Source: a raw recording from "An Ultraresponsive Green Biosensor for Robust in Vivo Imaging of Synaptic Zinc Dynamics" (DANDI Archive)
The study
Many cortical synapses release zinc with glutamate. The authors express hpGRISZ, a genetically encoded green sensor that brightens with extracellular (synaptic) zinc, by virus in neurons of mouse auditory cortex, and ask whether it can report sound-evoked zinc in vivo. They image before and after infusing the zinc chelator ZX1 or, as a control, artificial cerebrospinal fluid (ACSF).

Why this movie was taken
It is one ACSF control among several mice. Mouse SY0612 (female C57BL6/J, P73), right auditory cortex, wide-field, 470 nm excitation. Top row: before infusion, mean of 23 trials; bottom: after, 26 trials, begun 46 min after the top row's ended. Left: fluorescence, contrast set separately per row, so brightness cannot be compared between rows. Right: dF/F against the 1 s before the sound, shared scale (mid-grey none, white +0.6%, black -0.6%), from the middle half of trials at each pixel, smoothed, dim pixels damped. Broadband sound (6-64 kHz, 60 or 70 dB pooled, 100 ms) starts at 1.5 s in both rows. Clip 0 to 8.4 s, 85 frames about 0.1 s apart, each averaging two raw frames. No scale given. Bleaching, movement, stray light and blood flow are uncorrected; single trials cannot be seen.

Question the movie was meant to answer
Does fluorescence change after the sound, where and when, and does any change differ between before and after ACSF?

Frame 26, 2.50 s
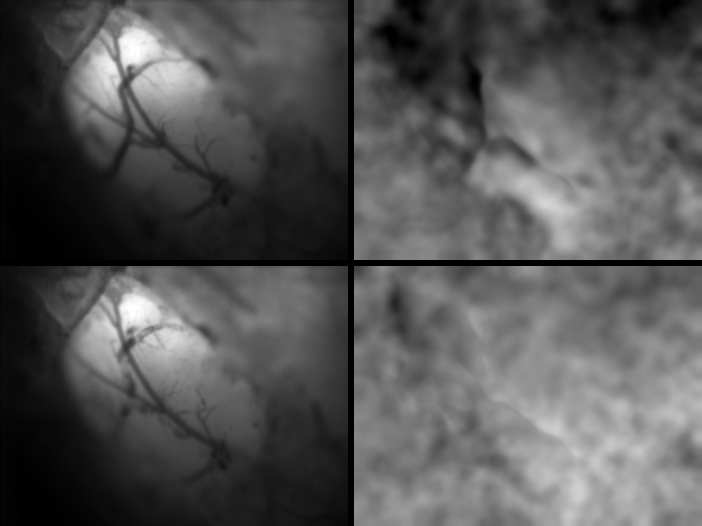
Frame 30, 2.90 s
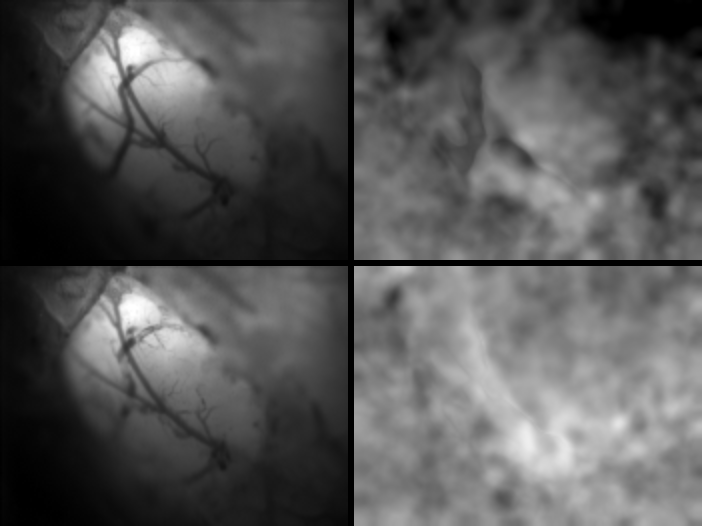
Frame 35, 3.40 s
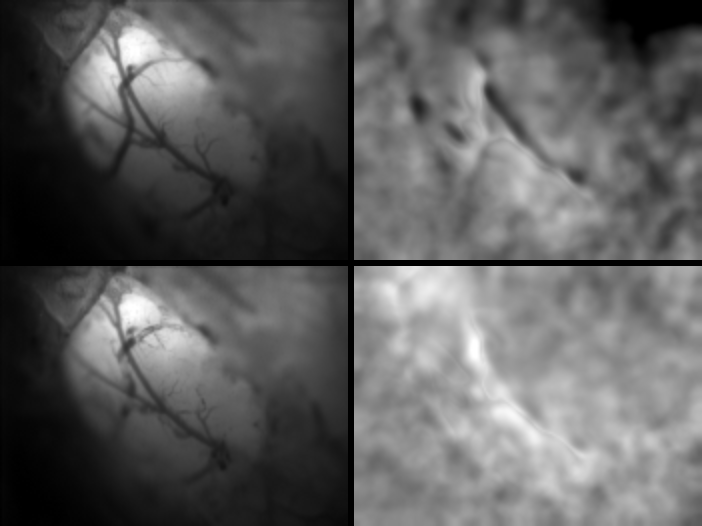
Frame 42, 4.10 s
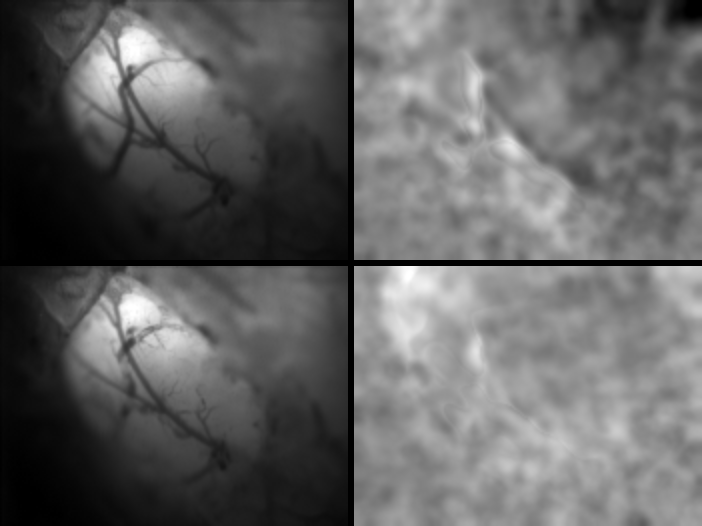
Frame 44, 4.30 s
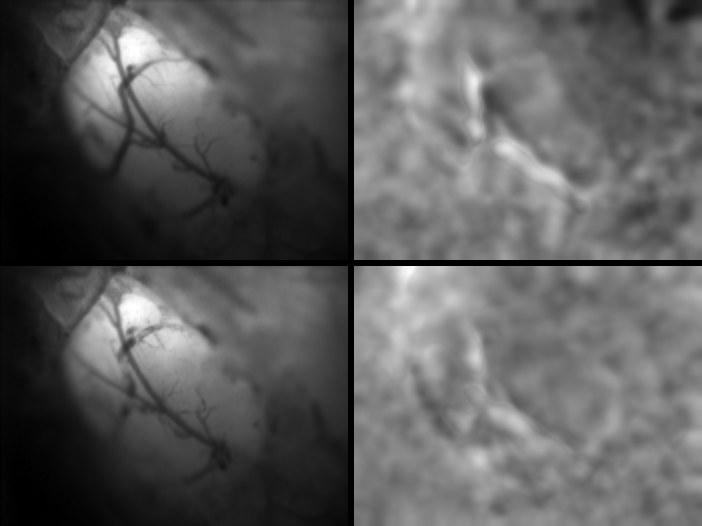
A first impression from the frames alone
The late vascular signal has opposite sign after ACSF: vessels brighten where they had darkened before infusion. Before infusion the proximal vessel and tissue beside it dim by about 0.3-0.4% from 1.9 s and recover by about 3.3 s. After ACSF that dimming is nearly absent. Instead a continuous bright band builds along the same vessel line from about 2.8 s, peaks near 3.3-3.4 s with diffuse tissue brightening, and fades by about 4.1 s. The band has little dark partner edge, so pure sideways shift fits poorly. Less absorbing blood (constriction, or an inverted or undershoot-only blood response) is possible. As a guess, a spreading depolarization or local ischaemia caused by infusion could leave cortex with weak evoked activity and inverted neurovascular coupling; such events are known from other work to impair coupling for a long time. The notes allow less blood in the vessel but do not treat it as a reversal of the evoked blood response.

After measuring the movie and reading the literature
Vessel brightens after a weaker sound-evoked dimming
In one mouse the line of surface vessels does look bright about 2 seconds after the sound following control infusion, but the proximal vessel and the margin beside it already went dark then bright before infusion, so the change looks more like a smaller dark phase, perhaps slightly earlier, than a reversed blood response; blood itself was not measured.

When cortex is driven by a sound, its vessels carry more blood for a second or two. Blood absorbs blue and green light, so an uncorrected green sensor looks dimmer near vessels and brighter when blood falls. The first reader saw dimming before ACSF and a bright band along the same vessel afterwards, and proposed that the vascular signal had changed sign.

What cannot be tested comes first: there is no blood measurement, no single trial and one mouse with this band. Cause is inferred.

The pictures do show the change. Before infusion the proximal vessel dims to -0.46% at 1.9-2.6 s; after it barely dims (-0.05%) and brightens to +0.33% at 3.2-3.6 s. But two different phases are being compared. Before infusion this vessel also goes dark and then bright, reaching +0.26% relative to the lit field against +0.25% after. Plain averages give +0.28% and +0.18%, with the dark phase falling from -0.25% to -0.08%, so trimming of trials did not create it.

In 2 of 2 boxes on the reported structures the before and after time courses match (r 0.83-0.92), with a lead of 0.2-0.5 s depending on field subtraction. This counts for less than it seems: only 6 of 34 tiles behave so, and up to 23% of tiles in one other mouse reach r 0.83 with the proximal trace. With gradients removed, the late maps correlate 0.41, while the after band is the negative of the before dark phase (r -0.68). A smaller dark phase is secure for the proximal vessel; an earlier sequence is less so.

The band is only partly vascular. The proximal core exceeds its flanks by 0.15%, the oblique core by 0.03%, within noise. Tissue nearby is brighter too, and a vessel excess of 0.03-0.05% remains to about 8 s. The reader was right that sideways shift fits poorly: at most 0.012% against 0.07% measured. A 0.1% clearing of the vessel would match, and scattered light would give most of it.

The band appears in 0 of 5 other movies. Vessel excess does turn from negative to positive in 2 of 5, both ZX1, by more than here, and in 0 of 2 other ACSF mice, so such changes are not specific to ACSF.

Blood-driven fluorescence of both signs, including vessel-shaped brightening with plain GFP, is known (PMC12119086). The source paper could not be read. I judge the observation partly right, the reversal unsupported, and a smaller ordinary dark phase most likely (about 60%).

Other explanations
1. Real late fall in vessel blood (constriction or undershoot) stronger after ACSF: about 18%. For: the proximal core exceeds flanks by 0.15% without a dark partner; synthetic sideways shifts give at most 0.012% vessel excess, data 0.07%, and a vessel clearing by 0.1% gives 0.07%. Against: the oblique core does not exceed its flanks; the excess lasts to 8 s; the bright phase of the proximal box, relative to the lit field, is as large before. Test needed: reflectance; cannot be run.
2. Additive or scattered light, which raises dF/F more in dark cores: about 12% as main cause, probably contributing. For: absolute change in the proximal box is nearly flat with brightness (+0.39 to +0.46 raw units, slope 0.02-0.07%, r2 0.01-0.07); 0.5 raw units of haze predicts 0.047%. Against: less than the 0.073% measured.
3. Focus change: about 7%. For: blur of sigma 0.5 px predicts +0.16% in vessels. Against: adding it hardly raises R2 and its sign flips between fits.
4. Spreading depolarization or ischaemia with inverted coupling: about 3%. Infusion was not imaged; no inversion at matched phase was found. The first reader offered it as a guess.

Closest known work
Nearest: PMC12119086 (opened, passages): GFP signals in mouse cortex, two-photon and wide-field, rise and fall with vessel constriction and dilation, at sizes like real sensors, sometimes as bright vessel-shaped patterns attributed to constriction. Same: vessel-shaped and diffuse changes of either sign. Differs: visual stimuli and locomotion, control GFP, no infusion. Left as new: only a before/after ACSF change in one mouse, cause untested.
PMC10853926 (opened, passages): whisker-evoked changes in a serotonin sensor also appear with GFP. Differs: two-photon, no infusion.
PMC10352318 (opened, passages): apparent inversion in young mice is arousal-related constriction; adult blood volume peaks at 1.23 s. Differs: neonates, reflectance.
PMC3610342 (opened, passages): coupling impaired for hours after spreading depolarization, inverted after subarachnoid haemorrhage. Bears only on the reader's guess.
PMC5876454 (opened, passages): auditory cortex calcium imaging with ZX1 and vehicle infusion. Differs: calcium; no vessel analysis in passages read.

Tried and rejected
Sign reversal at matched phase: not supported, the before row has a bright phase of similar size in the proximal box. Pure sideways shift for the after band: rejected, synthetic shifts of about 0.02-0.03 px give at most 0.012% vessel excess. Focus change alone: not favoured. Display clipping: 0.57% of change-panel values before, 0.01% after, too few. Trimmed averaging: the display uses the middle half of trials, but the plain-mean panel shows the same signs and order, so trimming did not create the effect; it did change the sizes. Uneven trial composition, slow drift between trials or arousal cannot be excluded from averages of 23 and 26 trials. The dF/F baseline falls within its own 1 s, which may shift whole traces. Earlier wording that the whole sequence is shared by the field was withdrawn after the tile test (6 of 34), and 'weak' sign changes in ZX1 mice was corrected.

